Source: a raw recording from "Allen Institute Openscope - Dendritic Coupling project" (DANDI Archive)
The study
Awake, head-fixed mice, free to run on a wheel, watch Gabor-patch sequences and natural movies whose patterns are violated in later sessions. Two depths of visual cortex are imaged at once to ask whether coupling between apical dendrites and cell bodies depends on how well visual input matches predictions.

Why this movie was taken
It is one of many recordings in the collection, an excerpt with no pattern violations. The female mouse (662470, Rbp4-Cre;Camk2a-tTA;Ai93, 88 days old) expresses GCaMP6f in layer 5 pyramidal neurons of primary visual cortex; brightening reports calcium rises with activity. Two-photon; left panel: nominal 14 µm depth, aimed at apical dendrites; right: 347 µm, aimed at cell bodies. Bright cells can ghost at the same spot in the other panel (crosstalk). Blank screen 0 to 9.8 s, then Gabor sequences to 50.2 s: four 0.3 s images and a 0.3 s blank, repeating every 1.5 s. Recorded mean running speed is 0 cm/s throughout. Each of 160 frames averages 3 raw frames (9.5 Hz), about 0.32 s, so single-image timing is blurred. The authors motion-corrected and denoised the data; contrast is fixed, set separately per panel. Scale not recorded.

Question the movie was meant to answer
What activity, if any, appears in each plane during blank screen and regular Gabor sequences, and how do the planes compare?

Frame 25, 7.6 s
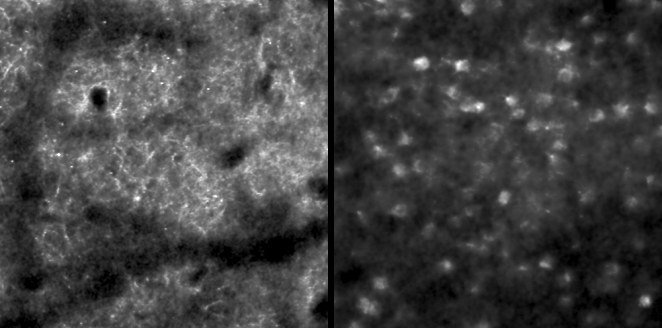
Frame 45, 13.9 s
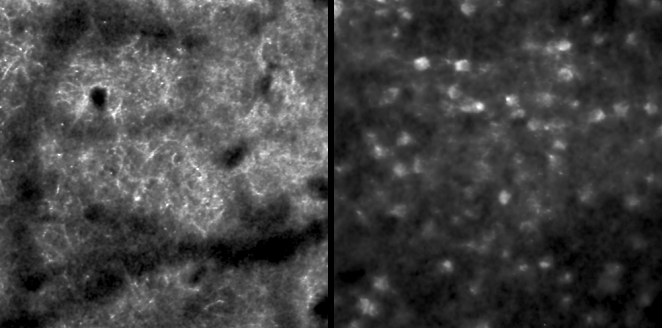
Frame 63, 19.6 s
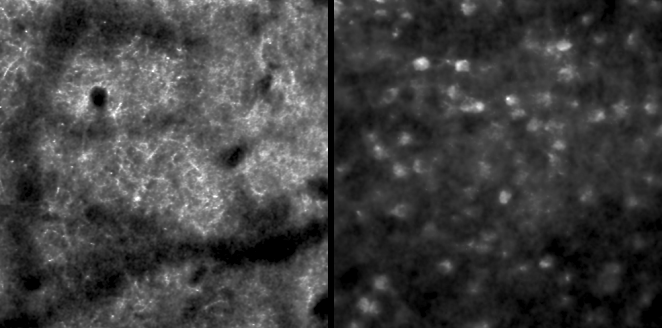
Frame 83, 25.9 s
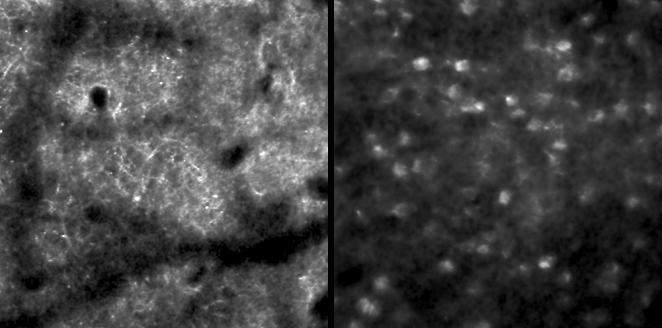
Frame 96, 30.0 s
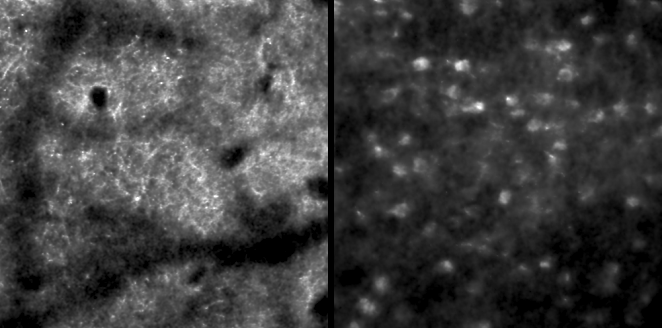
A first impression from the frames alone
The five cells that flared across the blank-to-Gabor transition flare again together about 35 s later, in a similar but compressed order. Seen: between 3.8 and 10.4 s five somata flare roughly in the order edge, star, corner, ring, lower edge. The edge to ring flares precede the first Gabor. Between 42.0 and 44.8 s the same five flare again: edge with star, corner, star again, lower edge, then ring. The corner cell also fires earlier, near 40.1 s. The notes record no clear burst of these five between about 11 and 39 s. Inference: this could be a spontaneous layer 5 ensemble that reappears when the network returns to a similar state. Established: recurring cortical ensembles are known from other work. Alternatives: these may simply be the most excitable or best-focused cells, the focal plane may have returned to its starting depth, or the list may have been selected after the fact. Ring and lower edge swap order, and there is only one repeat.

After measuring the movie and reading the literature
Same five deep neurons flare twice, 35 seconds apart
Five deep neurons in one mouse's visual cortex each flashed within a few seconds, stayed quiet for about half a minute and flashed again; the same cells came back together more than simple shuffling predicts, but not in a reliable order, and only one repeat was seen.

Do layer 5 cells that flare around the blank-to-Gabor transition form an ensemble that returns half a minute later? The limits come first. There is one repeat, in a 50 s excerpt of 480 from 37,411 raw frames, found after looking. Pupil and full-session traces are not available, and the one movie where the same cells can be followed shows no joint flare of all five.

The flares are real: 5 of 5 named cells peak at 3.8-10.4 s (dF/F 1.6-3.6) and again at 40.1-44.8 s, with no bursts between though they stay visible. Motion is at most 0.15 px and ghosts are faint. Averaging three frames blurs order below about 0.3 s, so the late edge-star order is unresolved; denoising may smooth decay tails, but neither averaging nor denoising should create separate flares 35 s apart (inference). Excerpting could make a chance coincidence look special.

Order is not supported: rho is 0.8 on main peaks (P 0.067), 0.5 with first onsets and 0.26-0.54 with a sixth matching ROI.

Membership is harder to dismiss. Six of 40 active ROIs fire in both windows and in neither case between; a scan over window pairs requiring silence expects 2.75, reached in 5 of 1000 shuffles. Within the 24 ROIs silent mid-clip, six recur against 3.0 expected (p 0.024; range 0.001-0.050), with windows chosen post hoc. A more conservative test gives 4.5 expected, p 0.20, and without the silence requirement the scan is at chance (p 0.43).

A slow change in activity remains my leading account, at about one half. Late event rate is 0.89 per frame against 0.25 mid-clip, but the first epoch, at 0.31, is hardly livelier than the middle, which counts against it. Supporting it, early and middle cells are also separate in two of four other movies, one of them weakly. Brain state itself is inferred.

A week later edge and star have no threshold-level events, though small rises at frames 18-19 accompany corner and lower events in a busy period. Focus return is not seen in the late epoch, apart from slight likeness of first and last blocks. Four of five first flares precede any Gabor and onsets are not phase-locked.

The nearest paper opened, PMC8376248, already shows recurring, partly transient ensembles in layer 2/3. What is left is one unordered layer 5 recurrence, suggestive but unreplicated.

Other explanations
1. A specific, unordered co-active ensemble that reappears: about 0.35. For: scan over all window pairs requiring silence between gives 6 cells vs 2.75, 5 of 1000 shuffles (0 and 2 of 1000 at other thresholds), selection-corrected but ignoring slow state; within-class shuffle p 0.001-0.050, not selection-corrected. Against: without the silence requirement the scan gives p 0.43 or 0.03-0.12 with a forced gap; one repeat; 0 of 1 matched movie shows all five together; 3 early cells do not return and 9 others join.

2. An ordered sequence replayed: about 0.03. For: rho 0.8. Against: P 0.067 before selection, 0.5 or less otherwise; corner fires first in the late epoch.

3. Focal depth leaving and returning: about 0.05. Against: frames 121-140 are no closer to 21-40 than middle blocks (R 0.889 vs 0.887-0.897; L 0.937 vs 0.935-0.941), and the cells stay visible. For: the first and last blocks are slightly more alike than the middle (R 0.899 vs 0.886; L 0.946 vs 0.934).

4. Visual drive: about 0.05. Four of five first flares start before the first Gabor; late onsets are scattered in phase; all-cell Rayleigh p 0.54. Lower's first onset follows the first Gabor by 0.3 s, so one onset response is possible.

5. Crosstalk, motion or denoising: about 0.02.

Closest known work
Nearest, opened (passages): PMC8376248. Layer 2/3 ensembles in awake mouse visual cortex occur in spontaneous and evoked activity and can persist for weeks; less than half of neurons stay active between sessions; sequences were sought with seqNMF in windows of about 1 s. Same: a recurring co-active set, turnover across days. Different: layer 2/3, minutes of data. Left as new here: only a single layer 5 instance over seconds.

PMC8853659 (not opened, search result only): pupil-linked arousal affects population activity in specific ways. Same: a slow state could select cells. Different: pupil measured.

PMC6974354 (opened, passages): about 40% of layer 5 somatic events attenuate before the tuft. Relevant to a side observation only; there soma-tuft identity was known.

PMC10192216 and PMC10860604 (opened, passages): earlier OpenScope Gabor datasets on stimulus responses.

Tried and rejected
- My draft claim that first and last parts were both livelier: rejected for the first part.
- Hypergeometric test in the silent class (p 0.20): replaced by the count-preserving shuffle because it is conservative. Over all 40 active ROIs it gave p 0.05; all-ROI label shuffle p 0.011 for overlap, 0.0003 with silence, windows post hoc.
- Circular shift (p near 0) ignores the late rise in activity.
- Correlation to each epoch's own average humps because noise is shared; separate 20-frame blocks used instead.
- Ring-lower co-firing a week later: the ring's frame-52 event is mostly spill from a cell about 12 px away; frame 3 remains.
- Edge bump at frame 13 a week later peaks about 12 px off the soma; edge 19 and star 18 are on or near the soma.
- Tuft partner of lower: patch 0.57 and 0.53 at 139 and 154 but at most 0.07 at 31-38, with similar somatic peaks. Soma-tuft identity unproven.

